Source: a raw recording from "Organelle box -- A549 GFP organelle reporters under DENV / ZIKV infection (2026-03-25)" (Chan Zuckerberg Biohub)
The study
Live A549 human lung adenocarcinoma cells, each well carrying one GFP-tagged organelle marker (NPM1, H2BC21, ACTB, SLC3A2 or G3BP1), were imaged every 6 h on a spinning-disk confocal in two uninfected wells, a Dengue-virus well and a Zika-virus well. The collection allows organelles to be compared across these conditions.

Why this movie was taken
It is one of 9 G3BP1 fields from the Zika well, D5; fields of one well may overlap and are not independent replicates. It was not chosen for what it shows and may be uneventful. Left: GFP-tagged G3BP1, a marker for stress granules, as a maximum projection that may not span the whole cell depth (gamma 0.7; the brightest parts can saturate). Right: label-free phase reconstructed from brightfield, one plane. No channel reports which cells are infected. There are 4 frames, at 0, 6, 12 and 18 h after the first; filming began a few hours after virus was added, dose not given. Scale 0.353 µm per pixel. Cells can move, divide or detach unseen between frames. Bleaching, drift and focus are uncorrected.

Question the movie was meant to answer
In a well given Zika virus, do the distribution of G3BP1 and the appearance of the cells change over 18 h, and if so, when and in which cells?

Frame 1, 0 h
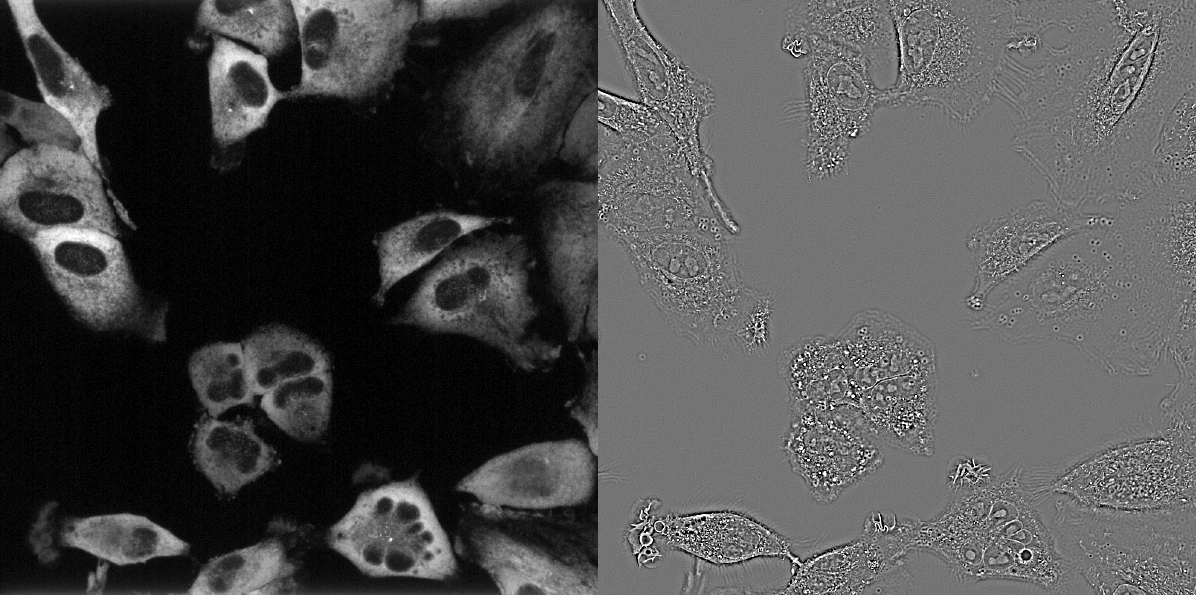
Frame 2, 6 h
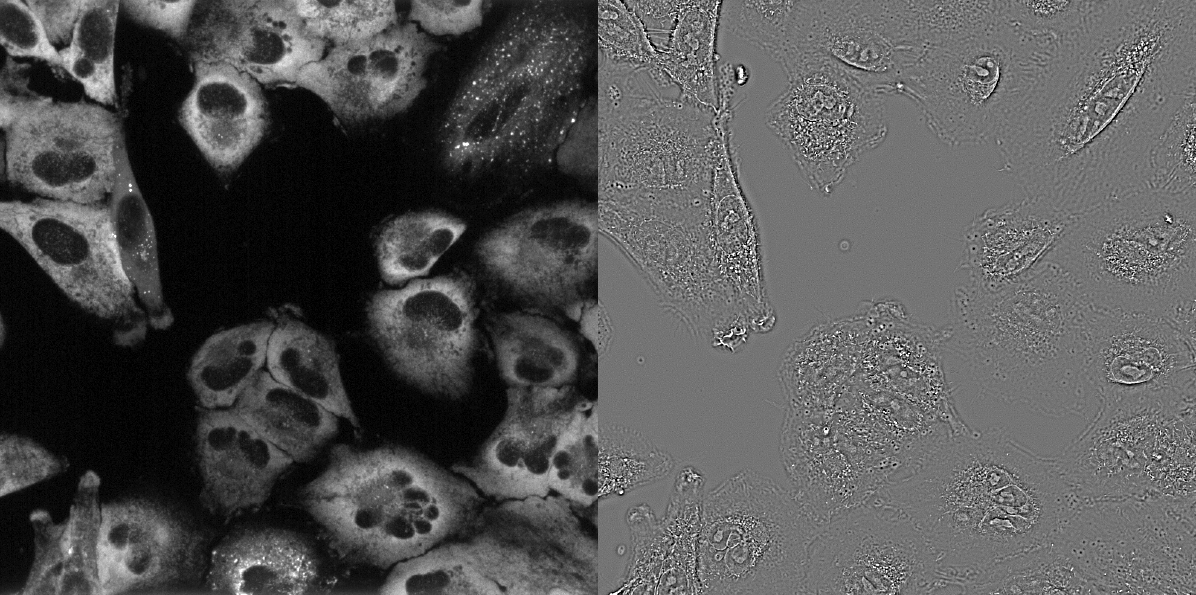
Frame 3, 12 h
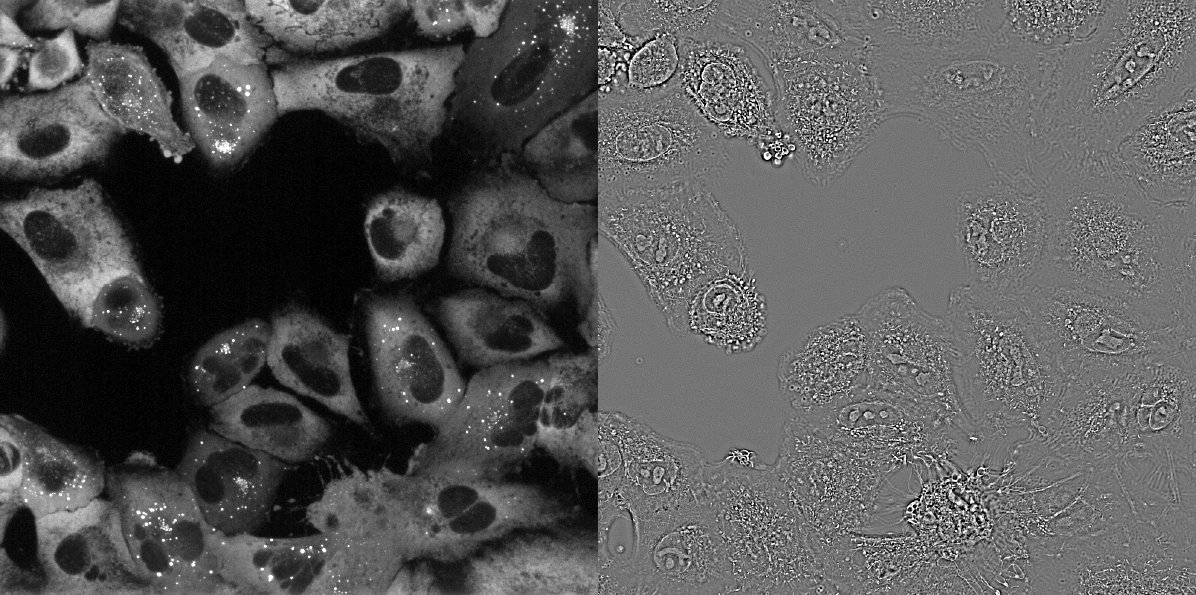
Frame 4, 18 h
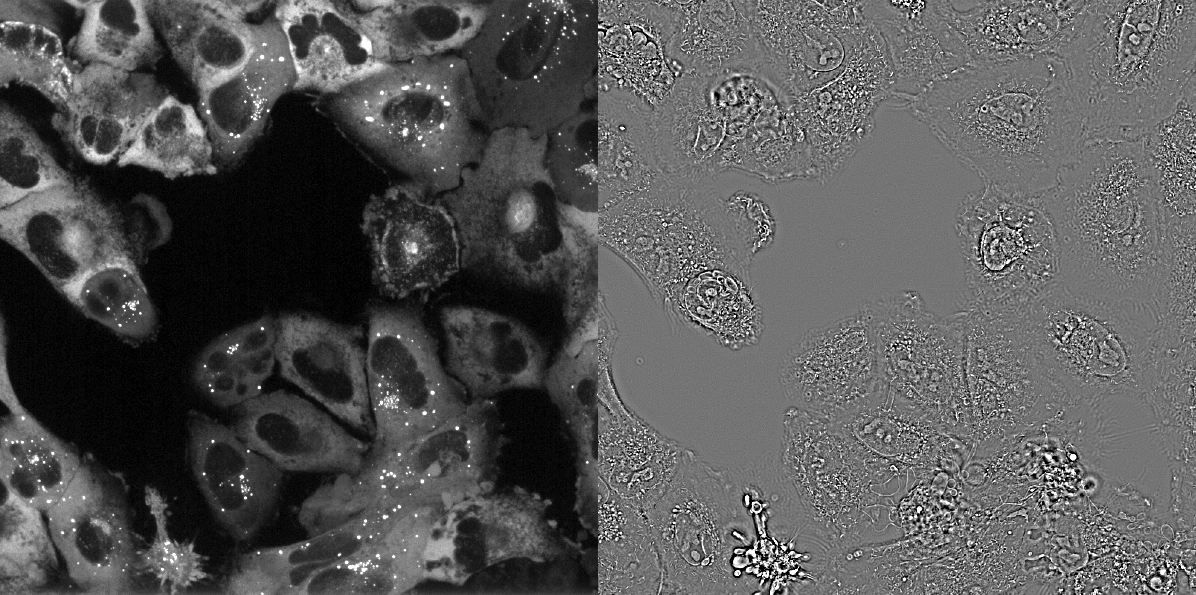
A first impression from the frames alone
Smooth G3BP1-rich body grows in a nuclear indentation, without granules. Seen: the right cell has a modest smooth zone in its nuclear notch at 12 h that is compact and several-fold brighter than the cytoplasm at 18 h. The left cell's oval nucleus becomes indented around a similar zone between 12 and 18 h. Neither holds prominent foci. Known: stress granules are discrete foci, and Zika replication membranes cluster beside the nucleus. Inference: this may be a second, non-granular state of G3BP1, held in an aggresome-like or replication-associated compartment that deforms the nucleus. Local thickness in the maximum projection could contribute, and lobed nuclei also occur without infection.

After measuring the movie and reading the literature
Stress-granule protein gathers beside nuclei after infection
In all four Zika or Dengue fields checked, but neither uninfected field, the stress-granule protein G3BP1 formed strong isolated patches at 12-18 h; in the two named Zika cells the patch was non-granular and lay in a nuclear dent, possibly where the virus replicates, which was not tested.

What cannot be tested comes first: no channel marks virus, ER, centrosome or cell volume. Identity and cause stay inferred.

The observation holds in both named cells. In the right cell the body in the nuclear notch brightens 1.8-fold from 12 to 18 h while the cytoplasm dims, so contrast goes from 1.7 to 4.6 without saturation. In the left cell an oval nucleus gains a concavity with a smooth zone about 2.3 times the cytoplasm. The left case is weaker: a rim nearby is equally bright, and its isolated contrast of 1.55 matches the best uninfected hit, 1.56. The right nucleus was lobed before the body became strong, so denting by the body is not shown.

Strong isolated bodies, smooth or granular, number 25 in 8 infected field-frames at 12-18 h, from 4 of 4 fields, against 0 in 4 uninfected field-frames. Two looser detectors failed to separate the wells, and at a lower cut-off controls also score. The three Zika fields are one well. The counts are of sites, not of infected cells.

Is this a second, non-granular state? Of three bodies followed from 12 to 18 h, two had dense foci at the same site at 18 h and one stayed non-granular. But at least two cells in the main field gained foci with no preceding body. The body is thus neither a clearly separate fate nor a necessary precursor. Six-hour gaps hide the route.

The most likely identity is the viral replication compartment. Published Zika viroplasms sit beside a bean-shaped nucleus at 12-24 h, and Dengue makes similar ones (PMC8699624). G3BP1 co-localises with dsRNA in Zika-infected Huh7 cells (PMC6613768). One A549 study reports no G3BP1 enrichment in Zika replication organelles (PMC10830107), which lowers my confidence.

A maximum projection can flatten material above the nucleus into a notch, and the display excerpt limits depth information. It cannot easily make the right body's sharp edge and absolute rise; it could have made much of the left zone. Averaging was not applied to the frames, and display scaling is fixed.

The ingredients are known. What remains is a live record of the non-granular zone appearing, and a two-cell hint that granules can later occupy its place. Dense sampling with a dsRNA or NS3 marker and a volume dye would decide it.

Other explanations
1) Local thickness or projection: about 10% for the right cell, 30% for the left. For: no volume control; bright thick rims occur in all wells, and the loose detector scores them in controls. Against: 4.6-fold contrast with a sharp edge and absolute rise in the right cell; 0 control hits in the isolated-body test at 12-18 h.
2) Aggresome or centrosome-Golgi collection without replication: about 20%. For: right position; uninfected cells have small juxtanuclear specks. Against: no comparable isolated body in two uninfected fields. Viroplasms surround the centrosome, so these overlap.
3) Fine stress-granule cluster below resolution: about 15%. For: dense foci at the same site later in two cells; streaks in the right body. Against: no discrete foci in either named cell; the left zone is the smoothest measured.
4) Dying or rounding cell: under 5% for the named cells, which stay spread. It may apply to the collapsed neighbour at 18 h.

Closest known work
NEAREST: PMC6613768 (opened by passages): G3BP1 goes from diffuse to strong co-localisation with dsRNA and with E protein in ZIKV-infected Huh7. Same protein and redistribution; fixed cells, no single-cell time course.
PMC8699624 (opened by passages): ZIKV viroplasm beside a bean-shaped nucleus, toroidal or spherical, 12-24 h, DENV-2 similar. Same place, time and nuclear shape; no G3BP1 in the passages read.
PMC10830107 (opened by passages): ZIKV in A549 RNase L-knockout cells, stress granules in 10%, G3BP1 not enriched in replication organelles. Same cell type and virus; opposite result.
PMC10754076 (opened by passages): live ZIKV compartments converging beside the nucleus, 50-300 um2; ER marker, not G3BP1.
PMC13517270 (opened by passages): NS3 builds a juxtanuclear compartment-like structure; no G3BP1.
PMC12282152 (abstract only): an arterivirus recruits G3BP1 to replication sites without stress granules.
LEFT AS NEW: live appearance of a non-granular G3BP1 zone in single cells, and foci later at the same site in two cells.

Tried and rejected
Three detectors, all reported. Checks did NOT separate conditions at low threshold: in a check the main movie at 18 h gave 5 smooth hits against 5 and 4 in the uninfected fields, because cell corners, rims and brighter neighbours score. The stricter isolated-body test did at 1.5 (25 in 8 infected field-frames against 0 in 4), but at the looser 1.3 the uninfected fields gave 14 hits in 4 field-frames against 54 in 8, so only strong bodies discriminate. It was written after the first two failed and after I had seen the movies. Uninfected hits reached 1.46 at 18 h and 1.56 at 6 h, close to the named bodies at 1.53-1.55, so the left cell alone is not outside the control range. A check returned nothing. One left-cell patch at 12 h lay outside the cell (0.007), so that ratio is not used. 'Several-fold' holds for the right cell only. No fraction of cells was counted.

